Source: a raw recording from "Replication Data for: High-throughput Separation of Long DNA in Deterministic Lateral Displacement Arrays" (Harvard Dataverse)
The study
The authors push purified, dye-stained DNA by pressure through PDMS arrays of micropillars (deterministic lateral displacement). Each pillar row is slightly shifted, so objects above a critical size should be moved sideways while smaller ones follow the flow. They vary DNA length, concentration, flow speed and array design.

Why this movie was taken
It is one of a series comparing two devices with different row shifts (1/50 and 1/20) at several pressures. Here: device 1 (row shift 1/50, pitch about 18 µm, gaps 2.8 µm), phage T4 DNA (166 kbp) at 2.3 µg/mL in 0.9x TE with Pluronic, 22 °C, 10 mbar, about 49 µm/s in the gaps (inferred; the speeds in the file list are inconsistent with the paper). There are no cells. The view is the array outlet; sample was fed in along one side, beside DNA-free buffer. Flow runs bottom to top (inferred). Grey is widefield fluorescence of YOYO-stained DNA; pillars are unstained. 10x, 1.6 µm/pixel, 220 raw frames 51.7 ms apart, 54.28 to 65.61 s of a 120 s recording; flow start unknown. Light smoothing, fixed contrast; brightness cannot be compared between movies. The inlet is not shown.

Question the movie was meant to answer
How is the DNA distributed across the array width at the outlet at this pressure, and is that distribution steady?

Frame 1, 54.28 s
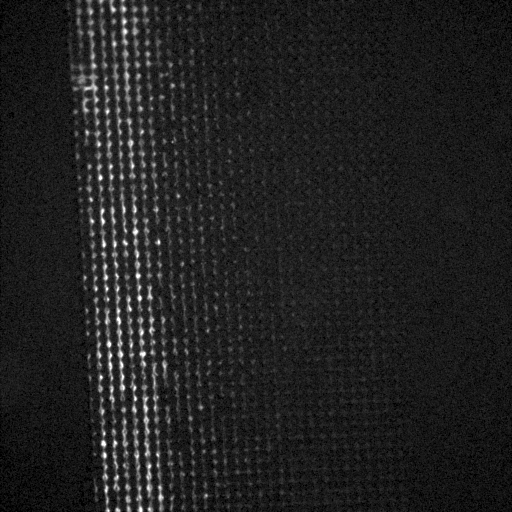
The system is long DNA driven through a microscopic obstacle course. Each phage T4 molecule (166 kbp) is a soft coil a few micrometres across at rest, comparable to the 2.8 µm gaps. The standard rigid-sphere estimate for a 1/50 row shift gives a critical diameter of about 0.6 µm [formula: PMC7770818], so a relaxed T4 coil should be bumped along the pillars instead of following the flow. DNA is not rigid, though: at about 49 µm/s, shear in the gaps probably stretches it faster than it can recoil, and crowded coils can interact. The movie asks where across the width the DNA emerges, and whether that position holds.

The DNA is already at the outlet and strongly uneven across it. Most YOYO signal fills about seven neighbouring lanes against one side, some 130 µm, then falls through a graded tail into a very faint lattice that reaches the far edge of the array. DNA within lanes looks beaded at the pillar pitch, probably because the roomy spaces between rows hold more DNA than the gaps.

Near the downstream end, a fluorescent body sits in one gap of the outermost bright lane, and DNA crosses between lanes beside it. Recordings of this array at 50, 100 and 500 mbar show a bright body in the same gap, so it is probably a lasting plug. Concentration at one side fits displacement, but without the inlet, one frame cannot prove it or show steadiness.

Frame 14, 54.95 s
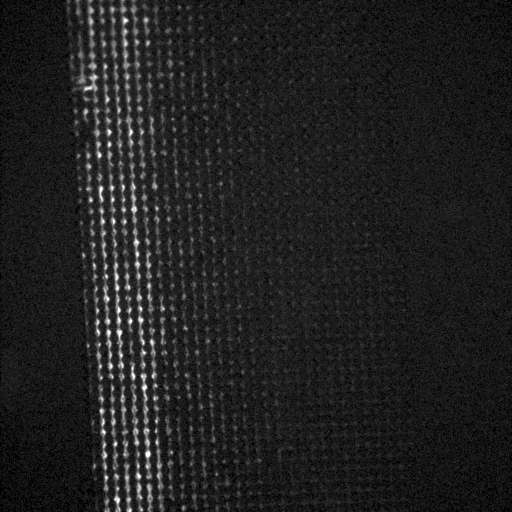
The DNA keeps streaming through the array while its distribution across the width holds. Molecules advance only two to three pillar rows in this 0.67 s, so this tests only brief fluctuations. The same seven or so lanes stay rich in DNA and the graded tail keeps its reach.

Within lanes, bright beads keep the row spacing, but which ones are brightest changes. That supports the idea that the pillar geometry sets the beads, with uneven numbers of molecules passing through them.

The clearest event is at the plugged gap. DNA arriving in that lane first curls round a pillar about two rows upstream, gathers in the next roomy space, then swings crosswise into the neighbouring lane on the row just before the plug. The bright, hooked bridge is therefore mostly arriving DNA turning sideways, as expected if the plug forces the flow to detour, although some molecules may linger there. The plug itself neither moves nor changes brightness. A DNA-poor stretch follows in the same lane, moving about two rows downstream, so supply to the detour is uneven.

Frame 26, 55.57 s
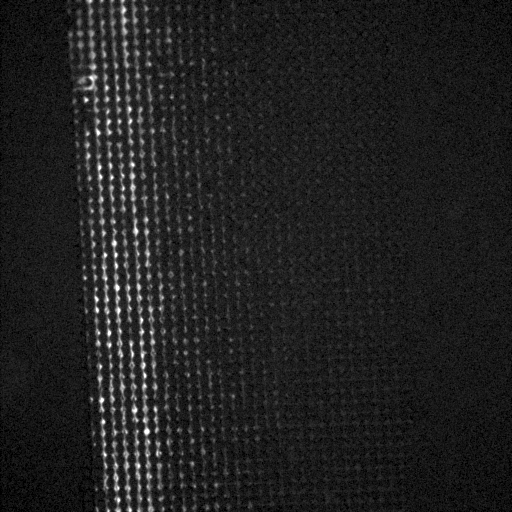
The DNA keeps moving through a steady distribution: parcels travel along the lanes while the same seven or so lanes hold most of it, with no visible widening or sideways shift. One unusually bright bead in the main band can be followed. It advances about two row spacings in 0.62 s, staying in its lane and lingering in one roomy space before the next. That is roughly 58 µm/s and confirms flow from bottom to top. Because this average includes the lingering, DNA must pass the gaps faster, so the inferred mean of 49 µm/s in the gaps is probably too low here. Faster flow through gaps and slower flow between rows would produce the lingering.

At the plugged gap, the hook becomes a loop around the pillar beside it: DNA crosses into the neighbouring lane just upstream of the plug, passes that pillar, and part of it turns back on the row just downstream. This is the path expected of flow going round a blocked gap, and it argues against simple tethering, though DNA can still be slowed or briefly draped over the pillar.

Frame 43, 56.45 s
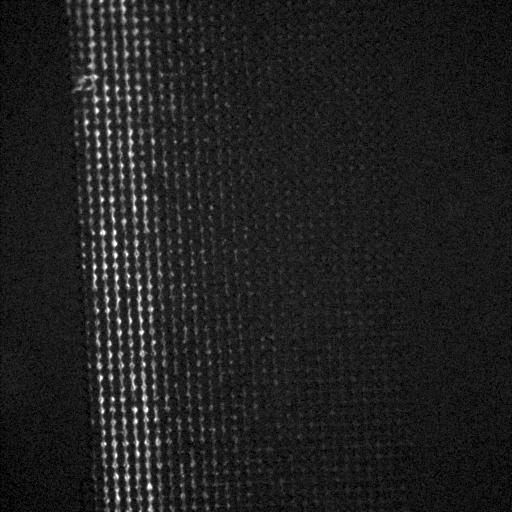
The DNA distribution across the outlet stays steady while its contents are renewed. DNA passes about three rows in this 0.88 s, and the pattern of bright and dim beads reshuffles. Even so, the same lanes carry most of the DNA, and the graded tail shows no lasting sideways shift.

At the plugged gap, the loop gives way to a ragged tangle with strands across the outer lanes, including one from the nearly empty outermost lane. DNA is probably entering the detour from both sides of the plug, in uneven amounts, so the crossing strands keep changing shape.

The DNA-poor stretch in the plugged lane covers only another row or so before reaching the detour, and brighter DNA fills in behind it. It is therefore a gap in the traffic, and its slowing suggests the plug backs up flow just upstream. Beyond the plug, that lane carries only about 60% of its upstream signal, while lanes toward the inner side of the band change little. The plug thus reroutes the outer lane without visibly moving the band as a whole.

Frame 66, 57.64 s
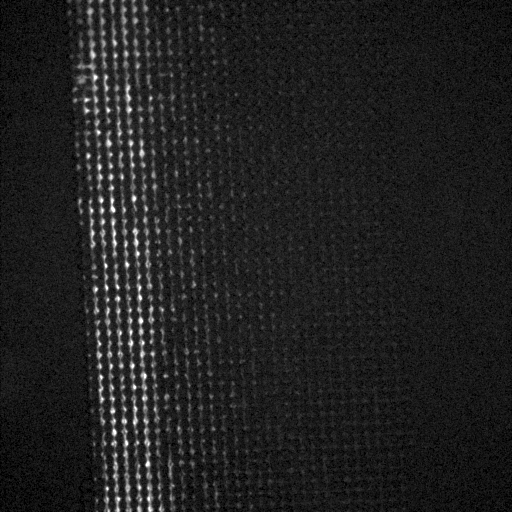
The DNA stream keeps renewing itself without changing its place: the same seven or so lanes and graded tail persist, now over some 3.4 s in total. On the outermost, nearly empty lane, a short patch of DNA advances about five rows in 1.2 s without changing lanes, roughly 70 to 75 µm/s. In the crowded core DNA moves at about 60 µm/s, while in the band's inner flank and the tail beside it the pace is nearer 77 µm/s. Crowded DNA may make the fluid more viscous, or bumped molecules may ride close to the pillars where flow is slow; the movie cannot separate these.

At the plug, the crossing just upstream of it dims while a crossing downstream of it brightens. Late in the interval a new one appears a row farther upstream. The detour therefore runs over several rows and shifts with the DNA reaching it. A faint crosswise strand also recurs between two tail lanes at the plug's level, where it was visible in the first frames, so a second, smaller disturbance probably lies there. Neither visibly moves the main band.

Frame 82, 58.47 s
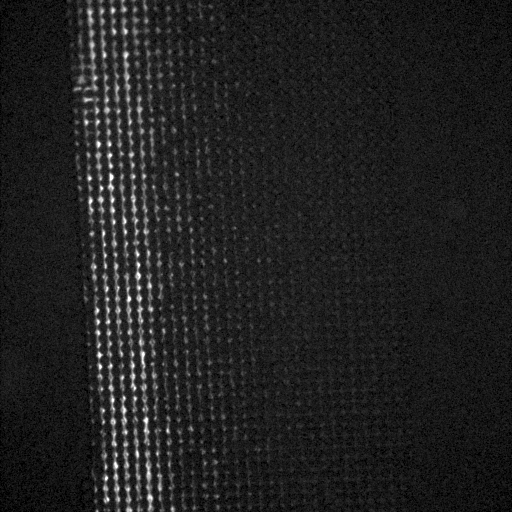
The DNA stream stays steady: after about 4.2 s the same seven or so lanes still dominate and the graded tail neither widens nor drifts sideways. Beads keep reshuffling. The patch on the outermost lane continues downstream for two to three rows, fading and moving more slowly than before as it nears the plug; molecules spreading apart along the flow could cause the fading, and backed-up flow the slowing.

At the plug, the crossing on its downstream side fades, while the one about two rows upstream brightens into a thick rung and another appears between it and the plug. DNA is probably arriving faster than the detour clears it, so more of it crosses early. Some may be draped over a pillar with its ends in two lanes, since the rung stays on its row while free DNA would move about three rows.

The faint crosswise strand in the tail fades out. It had recurred at the same place since the first frame, so it is probably a weak crossing site that is now receiving little DNA.

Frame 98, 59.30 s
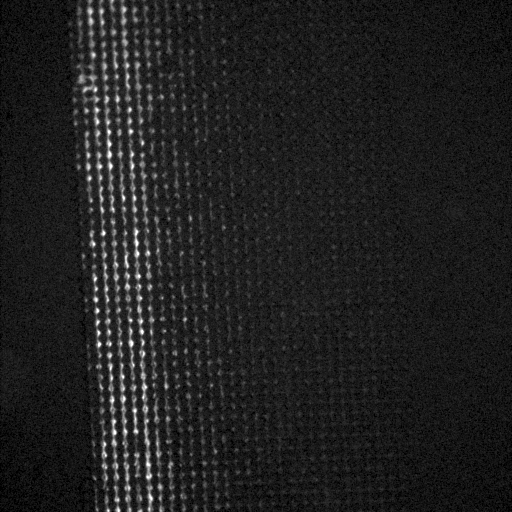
The DNA distribution holds while its contents keep moving: after 5.0 s the same lanes dominate and the graded tail shows no sustained sideways shift. Midway along the main band, a bright cluster of DNA advances roughly three rows within its lane. Near the outer edge, a sparsely filled stretch followed by brighter DNA moves downstream about as far. Both fit the earlier pace of the crowded core, so lane brightness there probably reflects uneven molecular traffic rather than fixed differences between pillars.

At the plug, the crossing about two rows upstream fades as the one just upstream of the plug brightens, and for a moment the two form a ring around one pillar. DNA has probably moved on from the first crossing to the next, one row in several tenths of a second, which is slower than in the open lanes. This fits a queue of molecules working round a blocked gap: they are delayed there but keep passing. The inner lanes of the band keep their course, so the disturbance stays local.

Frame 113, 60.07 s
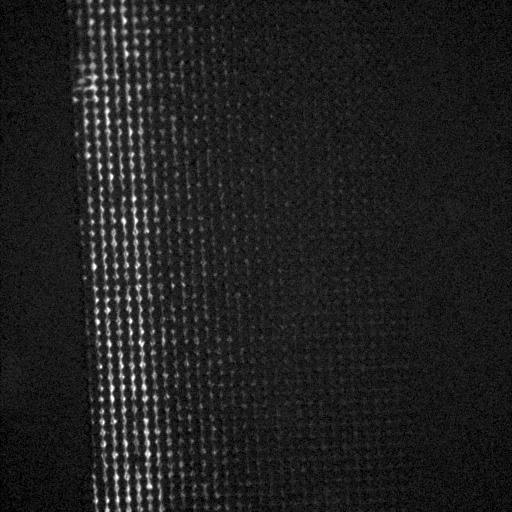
The DNA keeps flowing through an unchanged distribution: after 5.8 s the same lanes carry most of it and the graded tail neither widens nor shifts. In the outer part of the main band, the sparse stretch moves another two to three rows downstream, with brighter DNA behind it. This again fits traffic of uneven density in fixed lanes, although bead flicker blurs its edges.

At the plug, the bright crossing just upstream persists and a second brightens just downstream, while the one about two rows upstream stays weak. DNA is therefore again passing round the pillar beside the plug, out on one side and partly back on the other. Beyond the plug, the affected lane carries less than half of the signal it has just upstream. Some of its DNA has probably moved into the neighbouring lane, and some may simply be spread thinner where the flow runs faster past the bottleneck. Lanes near the inner edge of the band show no comparable loss.

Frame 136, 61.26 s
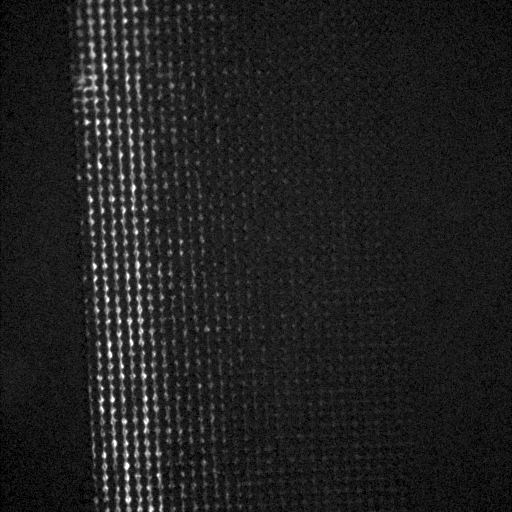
The DNA distribution stays steady: 7.0 s into the clip the same lanes carry most of the DNA and the tail keeps its reach. Bead brightness reshuffles, so molecules are still being exchanged within these lanes. A steady profile despite this turnover suggests a position set by the feed, the pillar geometry and the flow, although slower drift remains possible.

The detour round the plug persists throughout. DNA crosses from the outermost lane as well as from the plugged lane, and midway through the interval the crossing about two rows upstream strengthens again before weakening. Free DNA would move four rows or more in this 1.2 s, yet the main crossing stays on its row just upstream of the plug. Its place is therefore probably set by the blocked gap, while its brightness follows the DNA arriving; delayed or draped molecules could add to it. The affected lane keeps only about half of its signal beyond the plug, whereas the band's inner lanes pass with little change.

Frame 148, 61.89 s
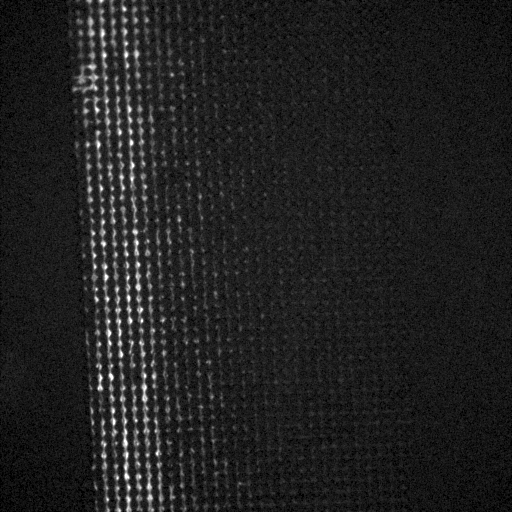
The DNA keeps renewing itself within an unchanged distribution: 7.6 s into the clip the same seven or so lanes dominate and the tail neither widens nor shifts. Near the outer edge of the main band, in the upstream part of the view, a bright parcel advances about two rows in its lane, pausing between steps. That is roughly 50 to 60 µm/s, the pace seen earlier in the crowded core.

At the plug, the crossing about two rows upstream fades early, while the hooked one just upstream of the plug stays bright. The strongest change is on the downstream side, where DNA gathers in the neighbouring lane and crossings back toward the plugged lane brighten. DNA that went round the plug is thus probably spreading back into the lane behind it, though only partly: that lane is still clearly dimmer beyond the plug.

Just upstream, sparse and bright stretches keep arriving in turn in the same lane. Both the plug and uneven traffic therefore shape what is seen here.

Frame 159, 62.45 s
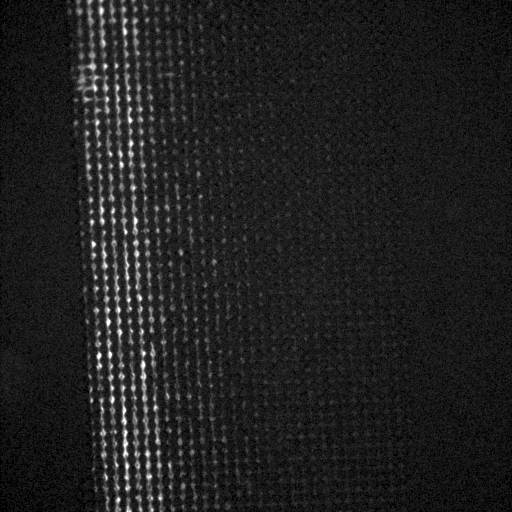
The DNA stream keeps renewing itself in place: 8.2 s into the clip the same lanes carry most of it and the tail neither widens nor shifts. In the outer part of the main band, bright DNA in two neighbouring lanes advances roughly two rows downstream in 0.56 s without changing lanes, about 60 µm/s. DNA at the inner edge of the band moves faster, at about 75 to 80 µm/s, so the crowded core still lags behind its flank.

At the plug, the crossings open into a ladder reaching about two rows upstream, and the rung farthest upstream strengthens while the one just upstream of the plug weakens. Downstream, a crossing back toward the plugged lane remains bright. DNA is probably spreading its detour over more rows as a bright stretch of the plugged lane arrives, though strands draped over pillars would look similar.

In the tail at the plug's level, the faint crosswise strand is visible again between the same two lanes, supporting a weak but recurring crossing site.

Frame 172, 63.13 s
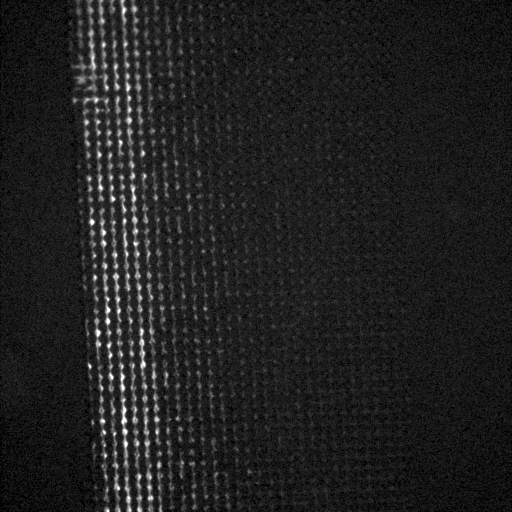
The DNA keeps renewing itself within an unchanged distribution: 8.9 s into the clip the same seven or so lanes dominate and the tail neither widens nor shifts. Bright parcels advance within their lanes, about two rows in 0.68 s in most of the core and nearer three at the band's inner edge. The pace therefore still differs across the band, with no visible lane change over this short distance.

At the plug, crossings on the downstream side dim while the one about two rows upstream sharpens late in the interval into a strand spanning several outer lanes. DNA is therefore being led sideways past more than one pillar before it reaches the plug. It stays on its row while neighbouring DNA moves on, so part of it is probably delayed or draped there, with arriving DNA adding to it. The bright lane runs right up to this strand, as expected where traffic meets a partial barrier.

The faint crosswise strand in the tail fades again; its repeated return to the same place fits a weak crossing site with intermittent supply.

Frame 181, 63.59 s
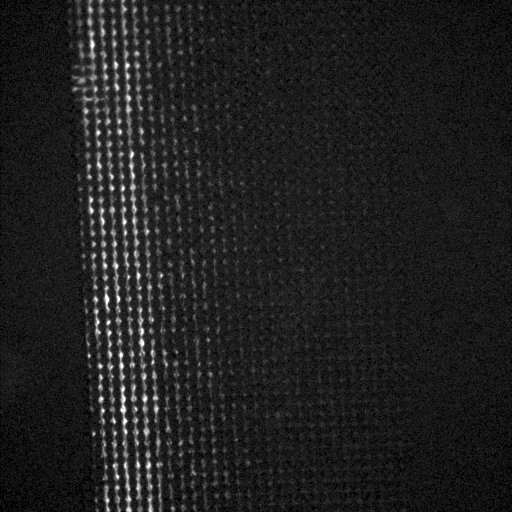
The DNA keeps renewing itself within an unchanged distribution: 9.3 s into the clip the same seven or so lanes dominate and the tail neither widens nor shifts. Midway along the main band, bright DNA near the outer edge moves only one to two rows downstream in its lane in 0.46 s, then seems to linger in a roomy space. This fits the earlier pace but is too coarse to refine it.

At the plug, the long strand shortens: its far end in the inner lanes fades, but the rung between the plugged lane and its neighbour stays almost as bright on the same row. Between that rung and the plug, the crossing that was strong earlier falls to about half, while one from the outermost lane brightens beside it. Most DNA in the plugged lane is therefore probably turning aside earlier, about two rows upstream, leaving the last row before the plug mainly to DNA from the outermost lane. This switch needs no release of tethered molecules, although some retracting strands could contribute.

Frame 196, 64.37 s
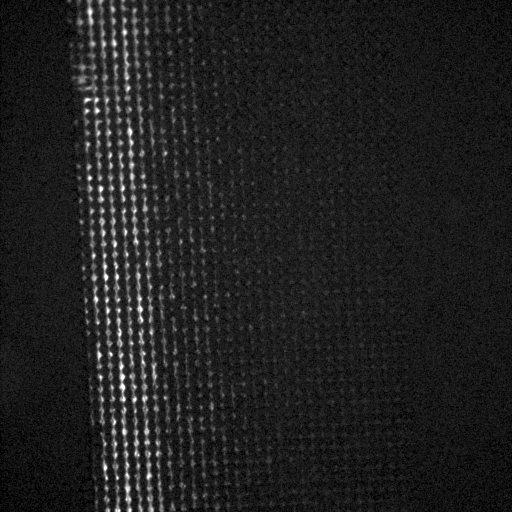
The DNA keeps renewing itself within an unchanged distribution: 10.1 s into the clip the same seven or so lanes dominate and the tail neither widens nor shifts. A bright parcel near the outer edge of the main band advances two rows in its lane, pausing in a roomy space before each step, while one nearer the tail covers about three. Row counts are coarse, but the difference matches the pace across many rows, about 55 µm/s in the outer core lanes and 76 to 79 µm/s at the band's inner flank. The crowded core really is slower.

At the plug, the crossing just upstream brightens again for a moment, then fades. Late in the interval, the row about two rows upstream, bright for over a second already, brightens further into a short, arch-like bridge between two lanes. DNA is probably gathering there on its way round, perhaps draped over the pillar with its ends in both lanes. The band's inner lanes keep their course.

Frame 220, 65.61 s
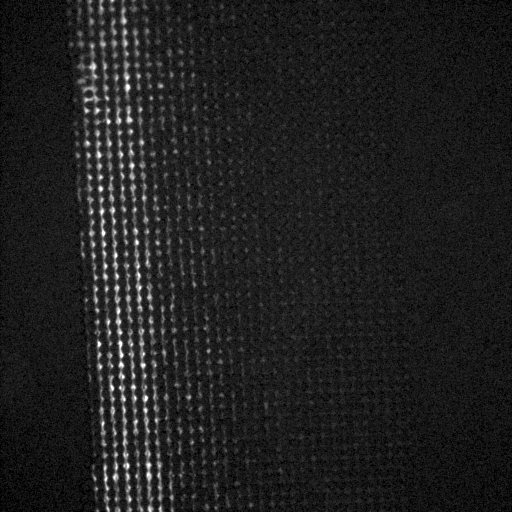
The DNA distribution stays steady to the end of the clip. Over 11.3 s the crowded core passes about 37 rows of flow and the tail about 50, yet the same seven or so lanes carry most of the DNA. The share in the six brightest lanes rises only from about 60 to 62%, a shift of a few micrometres toward the edge, too small to change the answer. Beads keep reshuffling, so the profile persists while its molecules are replaced. This answers the steadiness question for this window only. Concentration against one side fits displacement of T4 coils, but without the inlet it does not show how far they moved.

At the plug, the bridge about two rows upstream reaches its brightest and stays on its row for more than a second, while free DNA would move three rows or more. In the last 0.4 s a second bridge joins it to form a ring around one pillar. DNA is therefore probably draped or delayed at this pillar on its way round the plug. Beyond the plug, that lane still carries less than half of its upstream signal, while the band's inner lanes keep their course.

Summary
T4 DNA molecules are large, soft coils, and in this array those larger than the critical size should be bumped sideways along the shifted pillar rows. From the first frame (54.28 s) DNA already fills about seven lanes beside one edge, some 130 µm, with a graded tail inward. That profile holds to 65.61 s, while the molecules in it are replaced. DNA moves within its lanes at about 59 µm/s in the crowded core but about 80 µm/s at the core's inner flank and in the tail. Both exceed the inferred 49 µm/s, which is probably too low here. Beads keep the row spacing, probably because DNA slows in the roomy spaces between rows.

Near the downstream end, a fluorescent body that never moves fills one gap of the outermost bright lane. DNA reaching it crosses into the neighbouring lane and partly returns beyond it: as a hooked bridge (54.95 s), a loop round the next pillar (55.57 s), a long strand (63.13 s) and a ring (65.61 s). Some DNA lingers there for a second or more. Past the plug that lane carries only about half its signal; the band as a whole does not move.

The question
The movie answers this partly. It is clear on distribution: at 10 mbar the DNA leaves concentrated against one edge, in about seven lanes, with a tail that thins inward. Even the faint lattice beyond carries a little moving DNA, up to the far edge. It is clear on steadiness over 11.3 s, about 37 rows of flow in the core: the six brightest lanes hold 60 to 62% of the signal throughout, although individual beads differ.

It does not show whether the profile holds over the full 120 s, or how far molecules were displaced, because the inlet is not shown. Concentration at one side fits displacement without proving it, and this movie alone cannot show an effect of pressure.

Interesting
1. Plugged gap: the body stays in one gap for the whole clip, and a bright body sits in the same gap in recordings of this array at 50, 100 and 500 mbar. In other devices of this kind, clogs disturb the streamlines around them and change the critical size [PMC7770818]. I am confident that it is lasting and that DNA detours round it, less sure whether it is DNA or debris, or whether the lingering strands are draped over pillars. High-magnification imaging of sparse two-colour DNA, and of the gap after flushing or DNase, would test this.

2. Slow core: DNA in the crowded core moves about a quarter more slowly than in its inner flank and the tail. I am confident of the difference, unsure of the cause: higher viscosity where DNA is crowded, bumped molecules riding close to the pillars, or an effect of the edge. Passive tracer beads run with and without DNA, at several concentrations, would separate these.

3. Graded tail: some DNA lies outside the main band. It could be shorter fragments, molecules stretched enough to slip between pillars, or a broad feed. The tail is certain, its origin unknown. Imaging the inlet, sizing DNA collected from band and tail, and repeating at lower speed would separate these.

